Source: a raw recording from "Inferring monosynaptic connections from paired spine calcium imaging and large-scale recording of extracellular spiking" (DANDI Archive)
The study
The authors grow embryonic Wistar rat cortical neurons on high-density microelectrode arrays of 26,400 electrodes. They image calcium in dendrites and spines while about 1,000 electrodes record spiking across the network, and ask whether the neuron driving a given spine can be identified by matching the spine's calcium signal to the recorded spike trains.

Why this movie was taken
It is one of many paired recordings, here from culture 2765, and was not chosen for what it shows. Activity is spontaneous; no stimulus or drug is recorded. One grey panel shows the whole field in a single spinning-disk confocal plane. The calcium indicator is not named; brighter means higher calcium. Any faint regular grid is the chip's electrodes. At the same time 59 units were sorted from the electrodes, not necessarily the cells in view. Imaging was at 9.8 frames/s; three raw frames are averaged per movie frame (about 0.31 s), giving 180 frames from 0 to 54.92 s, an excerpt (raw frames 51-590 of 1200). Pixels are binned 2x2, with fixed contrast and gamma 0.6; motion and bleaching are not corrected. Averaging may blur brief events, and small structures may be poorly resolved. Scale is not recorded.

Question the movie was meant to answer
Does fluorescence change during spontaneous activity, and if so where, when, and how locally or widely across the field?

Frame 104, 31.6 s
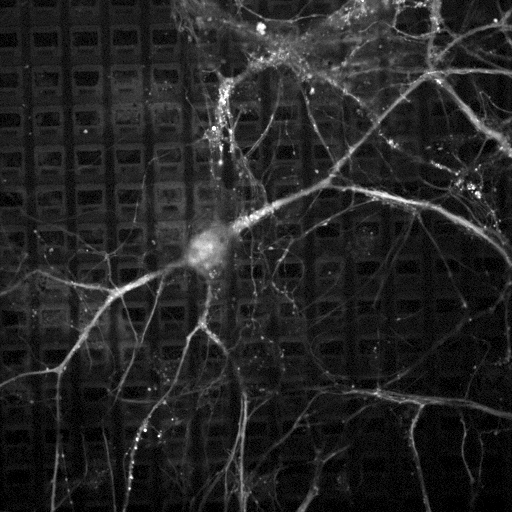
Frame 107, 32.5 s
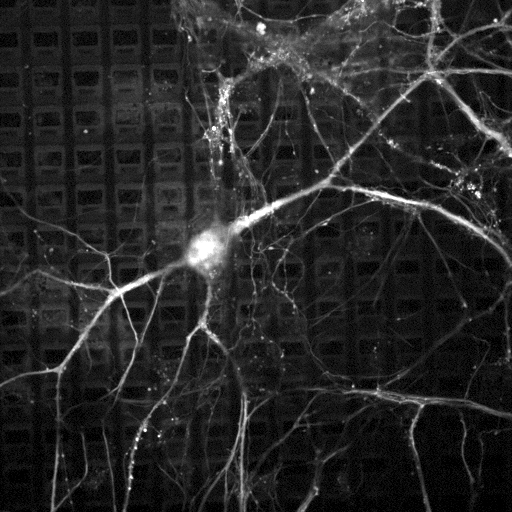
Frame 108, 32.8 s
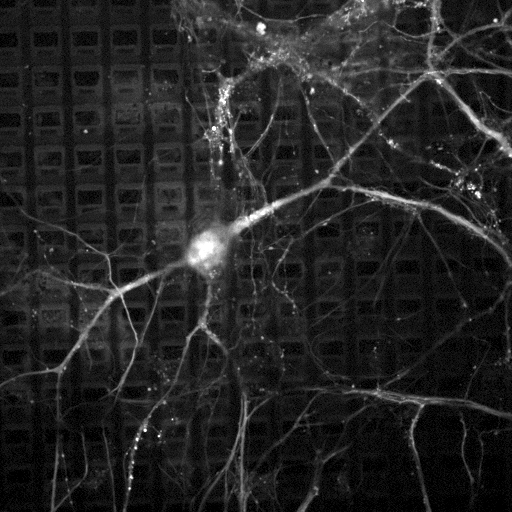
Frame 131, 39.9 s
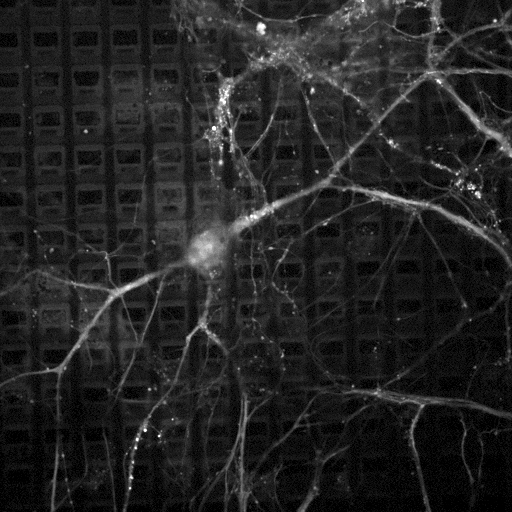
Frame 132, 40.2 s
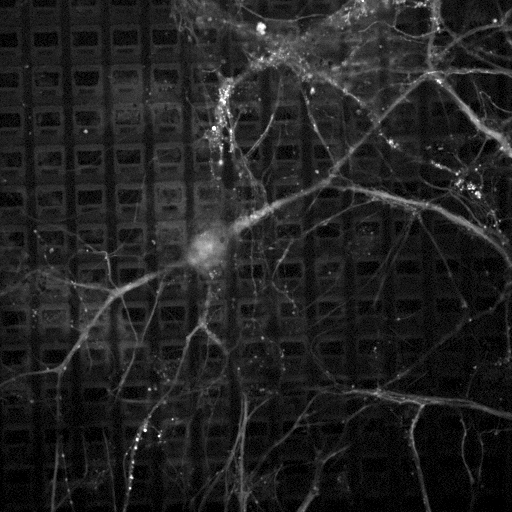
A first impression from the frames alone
The main neuron builds up calcium for about a second and the upper-right neighbour joins only at the end, twice. From 31.6 to 32.5 s and again from 46.3 to 46.9 s, this cell's soma climbed stepwise while the upper-right dendrite stayed nearly level until the last frame, then rose about 50 to 70%. At 11.0 s the main tree also rose one frame before that neighbour. The repeated order could mean that this cell belongs to an early-firing group which later recruits wider parts of the network. Two long events cannot establish a fixed order, and at 44.2 s the neighbour was already very bright in the first frame. Early firing does not show that this cell drives the neighbour.

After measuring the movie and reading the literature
A neighbouring dendrite joins both long bursts late
In both of the two long bursts filmed, one neuron kept loading calcium for about a second before a neighbouring dendrite clearly joined, but across 13 bursts that both answered the neuron was measurably earlier in only 5, tied in 7 and later in 1, so a fixed leading role is not shown.

Tests that would settle whether this neuron leads its neighbour (unaveraged frames, the rest of the recording, single-unit spikes, stimulation) could not be run. What follows is timing in 17 calcium events in one movie.

One whole neuron and the thick dendrite of another share the field. In both long bursts (2 of 2), the main cell loaded calcium for about a second while the thick dendrite stayed low until the last rising frame. From 31.6 s the main dendrite read 86, 131, 138, 127% above baseline and the neighbour 14, 18, 20, 56%. From 46.3 s they read 29, 82, 116% and 14, 22, 71%. Drift, repeated frames and saturation do not explain this. Averaging three raw frames into 0.31 s cannot create delays of 0.6-0.9 s, but it can blur separate sub-bursts into a smooth climb, and the one-frame lags at 11.05 and 18.1 s may be much shorter than a frame. The excerpt covers 540 of 1200 raw frames, which limits long bursts to two. The neighbour's soma lies outside the field.

The neighbour was not clearly silent beforehand. Its vertical branch was driven from the first frame at 31.6 s, and the thick dendrite's early signal could be bleed or weak firing. An impression that several neurites joined in the same last frame failed on measurement: the thin crossing neurite gained most a frame earlier.

Across events, the main cell responded in 17 of 17 and the neighbour in 13. In those 13 the main cell was earlier in 5, tied in 7 and later in 1. The mean lead is 0.05 s, unlikely by chance for the thick dendrite (p=0.029) but not for its vertical branch (p=0.096), and absent against the lower-right neurites (p=0.83). So there is a weak bias towards one neighbour, not evidence of leading the network. At 31.6 s the electrodes already show a network peak as the main cell starts, with a second at 32.2 s before the neighbour's rise. At 46.3 s the main cell does precede the listed peak, so an early role is not excluded.

I favour variable recruitment within bursts; its cause, such as threshold or input differences, is untested. None of the other five movies shows a clean repeat.

The dataset record does not discuss this, and the paper could not be opened. The nearest result I read, PMC4815764, already describes partly ordered and variable recruitment of sub-populations in bursts of rat cortical cultures. What remains is one calcium example from two long bursts.

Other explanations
1. The main cell belongs to a stable early-firing group that recruits the rest: about 23%. For: 5 of 13 clear leads against 1 reversal, p=0.029; and at 46.3 s the main cell starts before the listed network peak of 46.7 s. Against: 7 of 13 ties; no lead over the lower-right neurites (p=0.83); at 31.6 s the wider network already had a 235-spike peak when the main cell started. One neighbour is not 'wider parts of the network'.

2. The neighbour fires weakly from the start and nonlinear calcium reporting exaggerates its last spikes: about 9%. For: the vertical branch was driven from the first frame at 31.6 s. Against: it responds in a single frame in other events.

3. The main cell directly drives the neighbour: about 2%. A synaptic delay is milliseconds (established knowledge), and the neighbour was nearly silent in 4 main-cell events (7.1, 9.5, 15.7, 39.6 s).

4. Artefact of saturation, drift, soma kinetics or averaging: about 1% for the two long events. Averaging of 0.31 s cannot make a 0.6-0.9 s delay.

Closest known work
Nearest: PMC4815764 (passages read). Rat cortical cultures on 4096 electrodes; burst classes share partly similar sequences of sub-populations, and different sub-populations are recruited in different bursts. Same: variable, partly ordered recruitment. Differs: extracellular spikes in 10 ms bins. Left as new: only this calcium example of one cell and one neighbour's dendrite, in two long bursts.

PMC3704672 (opened): 'major burst leaders' consistently fire earlier at burst onset. Same: leader idea. Differs: 1000 bursts on electrodes.

PMC6554329 (passages read): varying burst initiation zones; putative leaders may reflect an origin outside the recorded area, a caution that applies to this small field.

PMC11555060 (passages read): rat cortical cultures on a similar HD-MEA; stimulation at 4 of 290 locations initiated bursts. Differs: causal stimulation, which is missing here.

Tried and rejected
- Saturation, drift, repeated frames: rejected.
- Slower soma kinetics: avoided by dendrite-to-dendrite comparison; cluster lags in other movies mix somata and dendrites and were not used.
- 'Several separate neurites join together at frame 107', suggested by a difference map: withdrawn after measurement.
- Clear reversals at 4.3 and 29.2 s, suggested by first-frame shares: withdrawn, their centroid lags (-0.01, -0.02 s) lie within noise; only 25.2 s exceeds it.
- First late-joiner detector: missed its positive control; replaced.
- Not possible: unaveraged frames, raw frames outside 51-590, unit spike trains, stimulation.

